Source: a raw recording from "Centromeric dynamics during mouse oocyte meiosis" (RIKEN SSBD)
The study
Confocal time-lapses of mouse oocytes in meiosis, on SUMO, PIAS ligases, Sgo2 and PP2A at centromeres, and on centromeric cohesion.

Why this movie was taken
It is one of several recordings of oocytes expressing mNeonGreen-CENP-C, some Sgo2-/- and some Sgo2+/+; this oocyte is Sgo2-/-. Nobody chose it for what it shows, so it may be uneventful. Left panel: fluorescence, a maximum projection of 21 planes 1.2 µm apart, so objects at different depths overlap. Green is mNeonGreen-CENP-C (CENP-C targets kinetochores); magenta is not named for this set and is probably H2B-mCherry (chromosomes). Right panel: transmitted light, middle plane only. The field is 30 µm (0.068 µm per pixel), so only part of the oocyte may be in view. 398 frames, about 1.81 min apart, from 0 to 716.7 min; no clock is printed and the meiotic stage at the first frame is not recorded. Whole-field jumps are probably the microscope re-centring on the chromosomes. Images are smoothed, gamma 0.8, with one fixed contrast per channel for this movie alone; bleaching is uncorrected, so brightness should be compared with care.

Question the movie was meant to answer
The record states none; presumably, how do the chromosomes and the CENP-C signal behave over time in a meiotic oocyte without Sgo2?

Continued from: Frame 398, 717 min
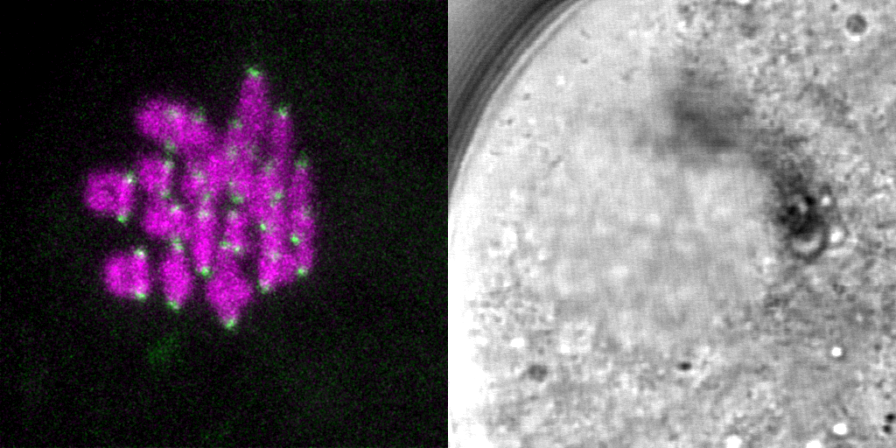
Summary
In meiosis I, chiasmata and arm cohesin hold homologues together as bivalents while kinetochores on spindle microtubules pull them toward opposite poles. This tension aligns bivalents until separase cuts arm cohesin; Sgo2–PP2A is known to shield centromeric cohesin so that sisters stay paired.

The oocyte probably starts in prometaphase I, its bivalents spread over about 20 µm with one isolated near a pole. They gather slowly, with one poleward edge bivalent leaving and rejoining near 92–115 and 135–150 min, and span about 14 µm by 181 min. At 256 min they form a plate 6–7 µm thick, seen edge-on with spindle fibres in view. From 265 to 303 min the plate appears to open, but the spindle also tilts: the pole patches draw in from about 30 to 24 µm and the clear zone shortens. Much of the later thickness may therefore be the view. Real movements continue: bivalents make repeated, reversible excursions, and the set loosens (457 min), tightens (547 min) and reaches about 17 µm at the end. The pole patches start about 20–22 µm apart and later lie about 25–29 µm apart. Neither homologue segregation nor a polar body is seen through 717 min.

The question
The movie answers it partly. In this Sgo2-/- oocyte, bivalents congress and align, then remain mobile on the spindle, while CENP-C foci persist at kinetochores. Clearly resolved bivalents keep homologues linked (0, 672 and 717 min), so arm linkage survives without Sgo2 for almost 12 hours. Close CENP-C pairs may be sister kinetochores; no parting of sisters was convincing.

The movie does not show whether Sgo2 loss releases sisters at anaphase I, because anaphase never came. Delay or arrest is plausible. Of two other Sgo2-/- oocytes from the same session, one split its plate into two sets at about 165–172 min and later held scattered chromosomes, while the other also stayed in metaphase I. The outcome thus varies without Sgo2. In other work, 61% of Sgo2-deficient oocytes extruded a polar body against 88% of controls, about 2 h later (PMC3816256). With no usable control recording and an unknown starting stage, I cannot separate Sgo2 loss from imaging stress. Bleaching prevents judging CENP-C amount.

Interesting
1. Edge bivalents move poleward and back with CENP-C foci about 5 µm apart (578–623 and 672–699 min). Linked homologues probably slide under unbalanced pulling. I am confident of the movement, not of a link to Sgo2. Kinetochore tracking in both genotypes, cold-stable microtubule staining and a checkpoint inhibitor would test attachment and signalling.

2. Bivalents differ in stretch: compact ones near the cortex have foci about 3 µm apart or less with bulging arms, while the protruding ones have foci about 5 µm apart (672, 717 min). Chiasma position could explain it; tilt or uneven tension could too. The longest bars carry several foci and are probably bivalents in line. Confidence is moderate. Three-dimensional measurements followed by chromosome-spread mapping of chiasmata would test it.

3. Faint CENP-C-channel patches lie beyond both ends of the set and turn with the spindle. They probably mark acentriolar poles, but whether they contain CENP-C or are autofluorescent is unknown. Imaging oocytes without mNeonGreen and co-labelling pericentrin would tell.

